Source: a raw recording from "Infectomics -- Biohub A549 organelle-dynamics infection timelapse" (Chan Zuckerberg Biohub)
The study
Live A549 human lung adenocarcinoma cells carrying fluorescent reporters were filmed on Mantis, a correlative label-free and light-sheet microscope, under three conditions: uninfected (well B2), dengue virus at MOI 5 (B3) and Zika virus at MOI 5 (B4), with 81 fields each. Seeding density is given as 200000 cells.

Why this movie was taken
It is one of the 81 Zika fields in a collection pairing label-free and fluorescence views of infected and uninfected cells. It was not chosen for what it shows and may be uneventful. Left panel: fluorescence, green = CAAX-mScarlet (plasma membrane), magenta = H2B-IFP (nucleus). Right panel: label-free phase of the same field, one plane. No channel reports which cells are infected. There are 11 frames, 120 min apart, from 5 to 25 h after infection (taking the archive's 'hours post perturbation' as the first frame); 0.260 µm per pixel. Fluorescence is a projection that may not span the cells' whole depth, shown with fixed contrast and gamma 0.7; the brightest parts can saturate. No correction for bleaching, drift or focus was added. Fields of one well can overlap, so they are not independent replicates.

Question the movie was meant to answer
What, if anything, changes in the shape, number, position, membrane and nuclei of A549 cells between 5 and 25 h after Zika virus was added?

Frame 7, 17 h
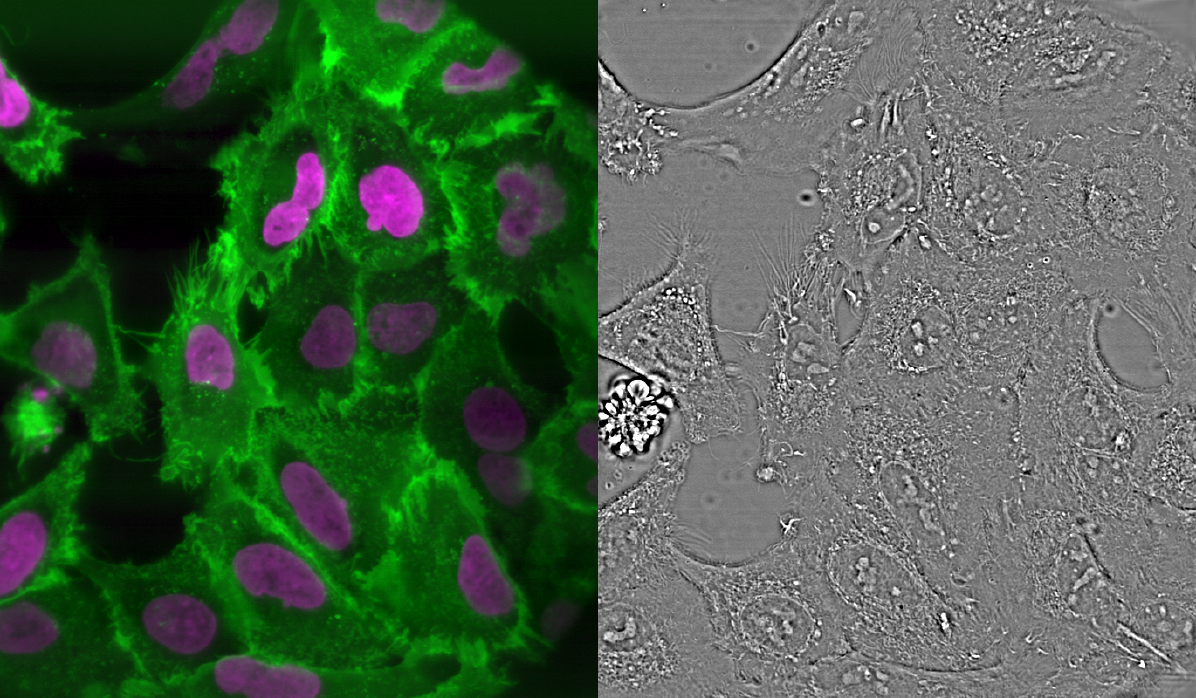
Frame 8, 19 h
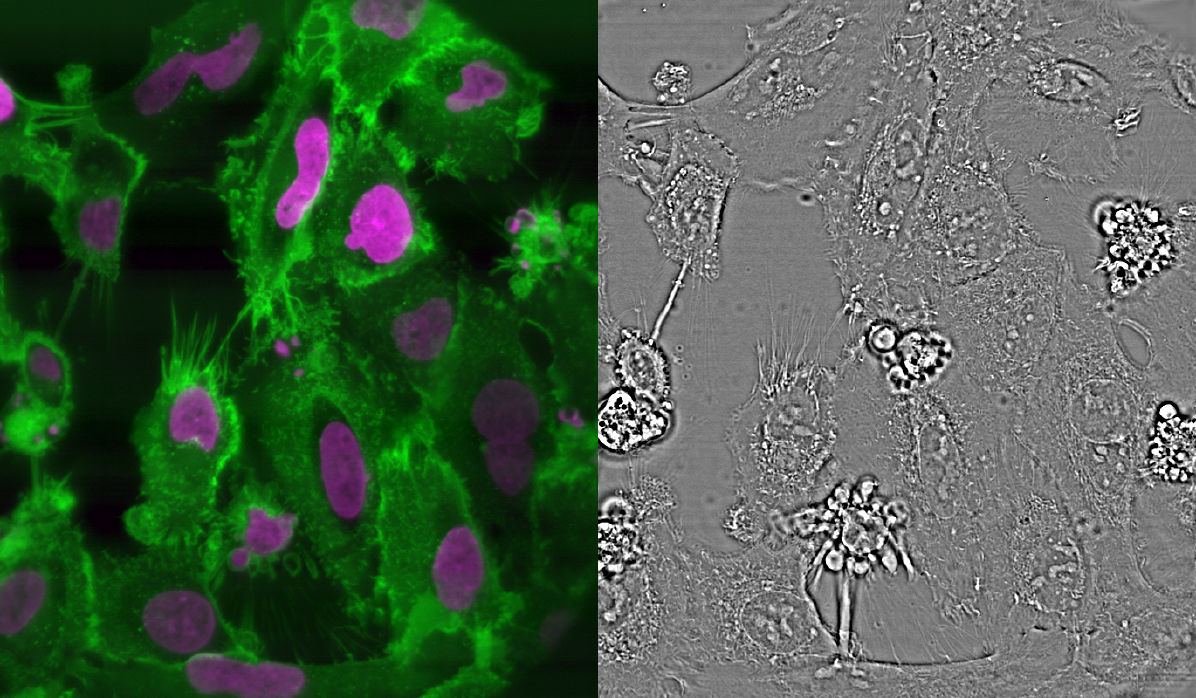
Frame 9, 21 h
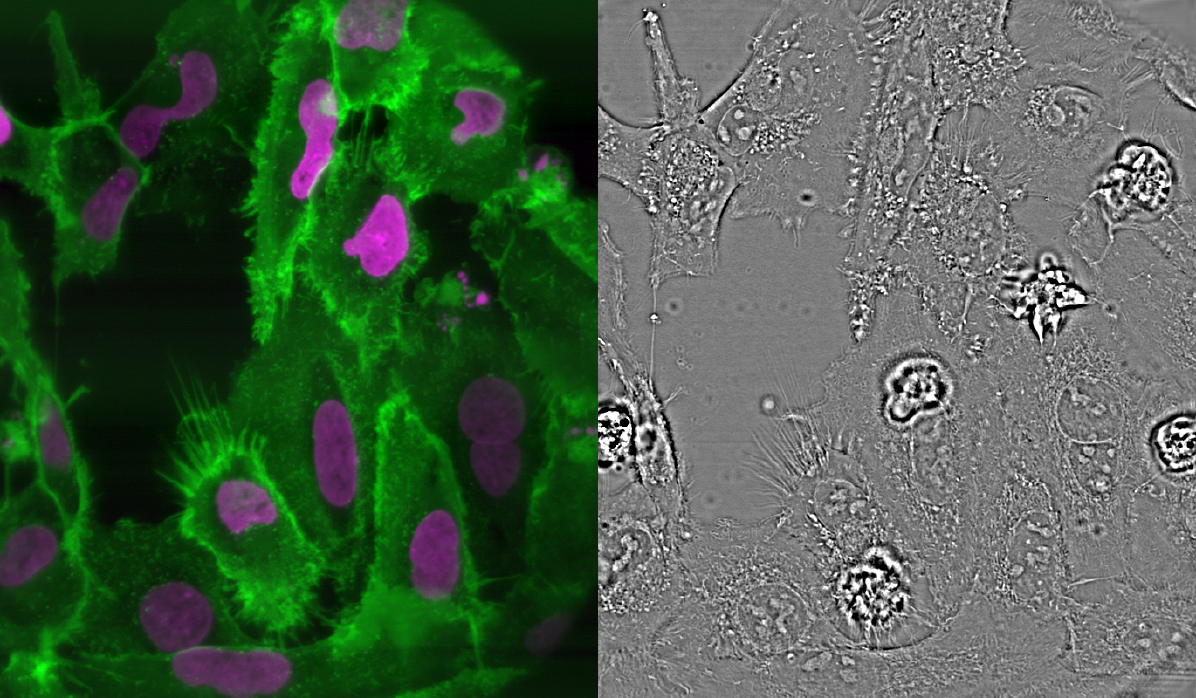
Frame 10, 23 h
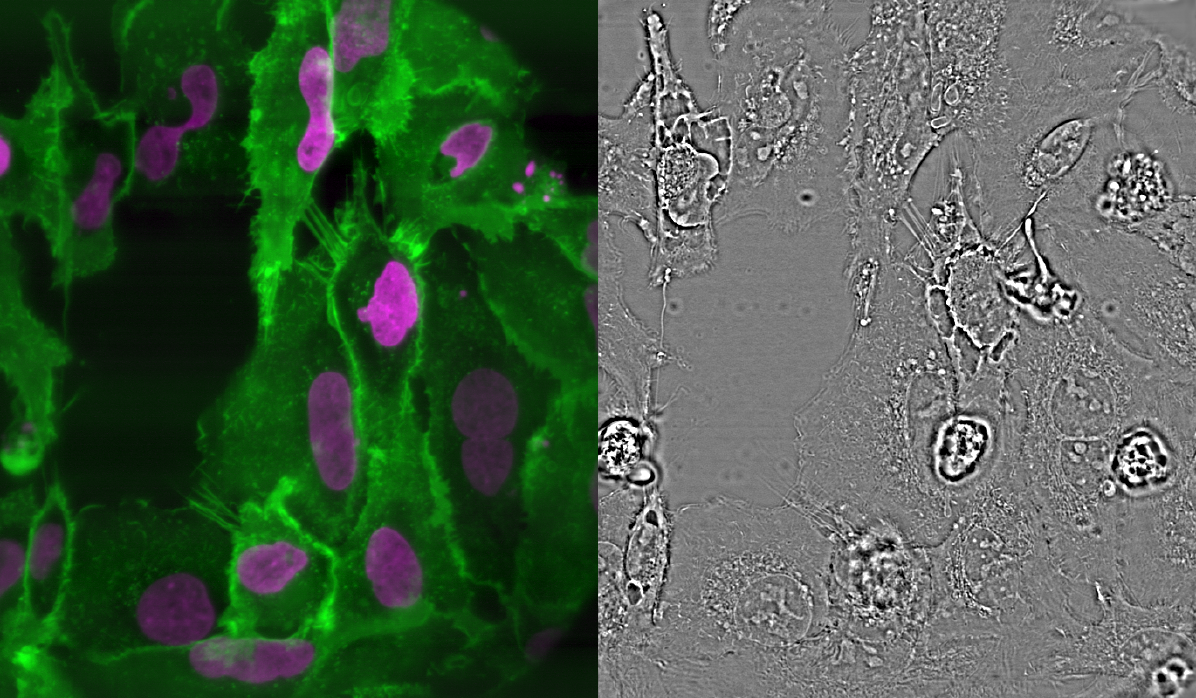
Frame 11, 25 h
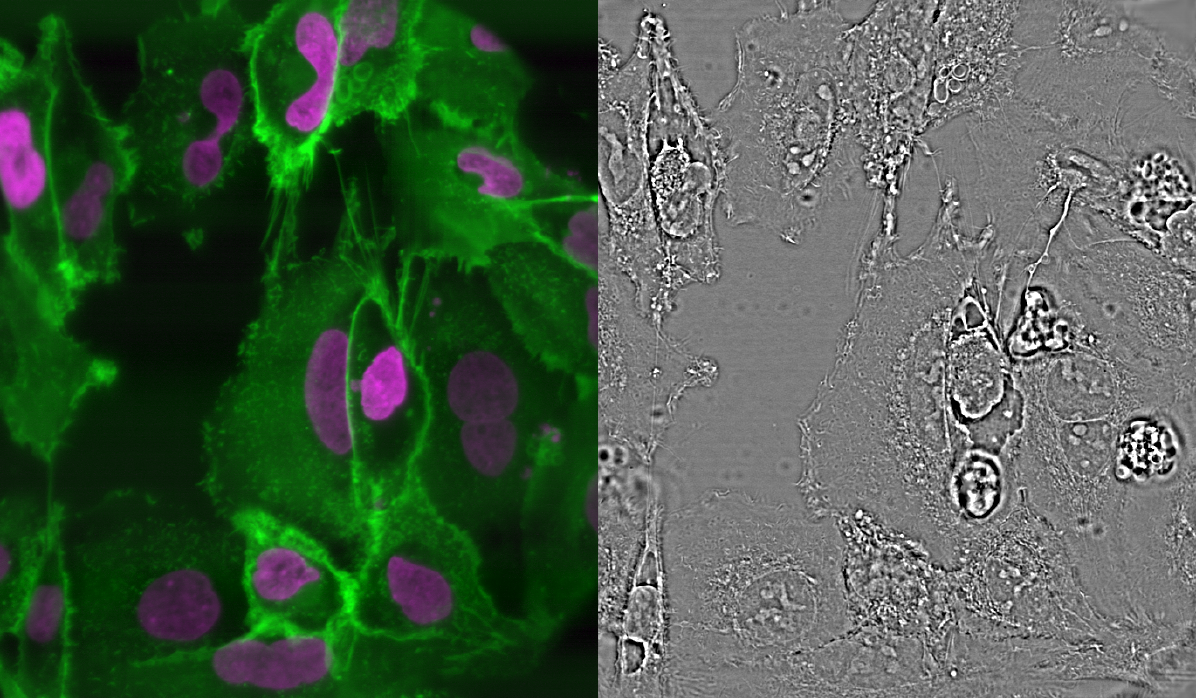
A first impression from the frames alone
Thick cytoplasm draws in around the nucleus while the CAAX membrane footprint stays spread. Seen: at 23 h phase shows a scalloped, dense outline around nucleus and organelles, with phase-clear spaces between it and a CAAX-mScarlet border further out. The upper left cell keeps this state at 25 h, and pockets still flank the bright nucleus. Nuclei are intact and there are no bleb clusters in these cells, so this differs from the earlier apoptosis. Three cells show it at about the same time, after the death wave. Inference: it could be cytoskeletal collapse over an adherent lamella, or giant vacuoles pressing on the cytoplasm. Established elsewhere: Zika can induce ER-derived vacuoles. It may be a second, slower cytopathic route.

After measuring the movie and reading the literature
Clear pockets around nuclei in Zika-exposed cells
Late in one Zika-treated field, three of about fifteen still-attached lung cells showed large clear pockets around a dense island of nucleus and organelles, which may be the giant vacuoles already described for Zika in other cell types, although this film cannot prove that or that the virus caused it.

The tests that would decide this could not be run: the film has no z-stack, ER or fluid marker, infection marker or later frames, and the five comparison movies were not scored blind. What follows is an observation in three cells with a tentative reading.

Three of about fifteen intact-nucleus cells (counted by eye) show, at 23-25 h, a dense island of nucleus and granular organelles, smooth pockets with sharp walls around it, and a CAAX border further out. Two were ordinary at 21 h; the slender cell already had small dark spots then. All three still show pockets at 25 h. The observation is confirmed.

The membrane measurements do not settle what the pockets are. CAAX across the dense edge gave outside/inside ratios of 0.96-1.56 (five measurements, three cells), against 0.70-0.90 in four rounded control or dengue-field cells. Spreads overlap, and in narrow cells the outer sample catches the bright border, inflating the ratio. Five of six inner-rim segments lacked a CAAX peak, but one reached 1.60, and a rounded control edge also lacked one (1.07). CAAX fell across one inner rim, and the slender cell's pocket was no brighter than its reference point (57 against 55). Pairing a fluorescence projection with a single phase plane could itself make a border appear beyond a dense body: a cell rounded above a flat layer would look similar. It would less easily make enclosed, strand-crossed pockets.

On shape, I favour giant vacuoles pushing the cytoplasm inward, about 55%. Contraction over a lamella (25%), overlap with neighbours (12%) and an optical effect (8%) remain open. 'Draws in' and 'collapse' are thus unproven, and a second, slower death route is untested: no death was seen from this state.

Counts speak against a general Zika effect. None of five other movies repeats it, including two of two other Zika fields. One Zika cell holds small vacuoles, at least two dengue cells show fine foam at 25 h, and one uninfected cell grows a single round vacuole. Neither uninfected field has pocketed cells, but there is one well per condition, so virus as cause is untested.

The record reports no phenotype. The nearest paper opened describes strong paraptosis-like vacuolation in Zika-infected myoblasts; a review and neural progenitors, 88% of virion-positive cells, agree. The 2017 original could not be opened. If the reading is right, only the live A549 view with a membrane marker is new. An ER-lumen marker with z-stacks, and blind counts over all fields, would decide.

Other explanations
1. Cell body contracts over a thin adherent lamella or retracts from it, about 25%. For: strands and fibres, smaller dense body of the bright-nucleus cell at 25 h, CAAX outside the dense edge; a rounded cell edge can also lack a CAAX peak (1.07). Against: closed pockets at both poles of the slender cell, concave walls.
2. Rounded cell on or between flat neighbours, so the border is partly theirs, about 12%. For: bright-nucleus cell is wedged beside an indented neighbour; CAAX falls across its left inner rim. Against: the upper-left cell has a free edge next to empty substrate.
3. Pure optical effect (halo, focus, mismatch of single-plane phase with projection), about 8%. Against: walls and strands have structure, neighbours are sharp.
Within the leading reading, macropinosome-like rather than ER vacuoles remain possible; the inner rim mostly lacks CAAX while small rings elsewhere are lined. Across all readings, stress, light exposure or dying neighbours could be the cause rather than virus.

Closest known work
Nearest opened: PMC7508361, Zika-infected human myoblasts with strong vacuolation, paraptosis-like, EM at 48 h, no caspase 3/7 rise. Same: Zika, vacuoles, no apoptotic look. Differs: myoblasts, later, EM.
PMC6971992 (opened): review of time-lapse and EM showing extensive ER-derived vacuoles in Zika-infected cells; ER origin is not shown here.
PMC9555206 (opened): hNPCs, 217 of 247 (88%) virion-positive cells vacuole-positive; cites HeLa, fibroblasts and astrocytes. Far more frequent than here.
PMC9431523 (opened): Zika in A549, impedance falls from about 24 hpi with rounding; retrieved passages did not mention vacuoles.
PMC5583673 (opened): renal cytopathic effect; no vacuole passage retrieved.
PMC5470047 (Monel 2017): not in the open collection, known only through citing papers.
PMC7697661: abstract only, vacuoles in infected hNPCs.
Left as new, if the vacuole reading is right: a live view in A549 with a plasma-membrane marker, in 3 cells.

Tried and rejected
Whole-frame phase spread and dark-pixel percentile as a vacuole index: dominated by dead-cell clusters, reaches zero at 19 h before the pockets. CAAX rim peak as a stand-alone test: fails on a control rounded cell (1.07). Phase darkness as proof of low density: pocket points range 81-154 around a background of 123. Radial step test kept only as weak support, since rays reach bright borders in narrow cells. Clear zones in control 003000 at 23-25 h: mitotic retraction with fibres and condensed chromosomes, not pockets.

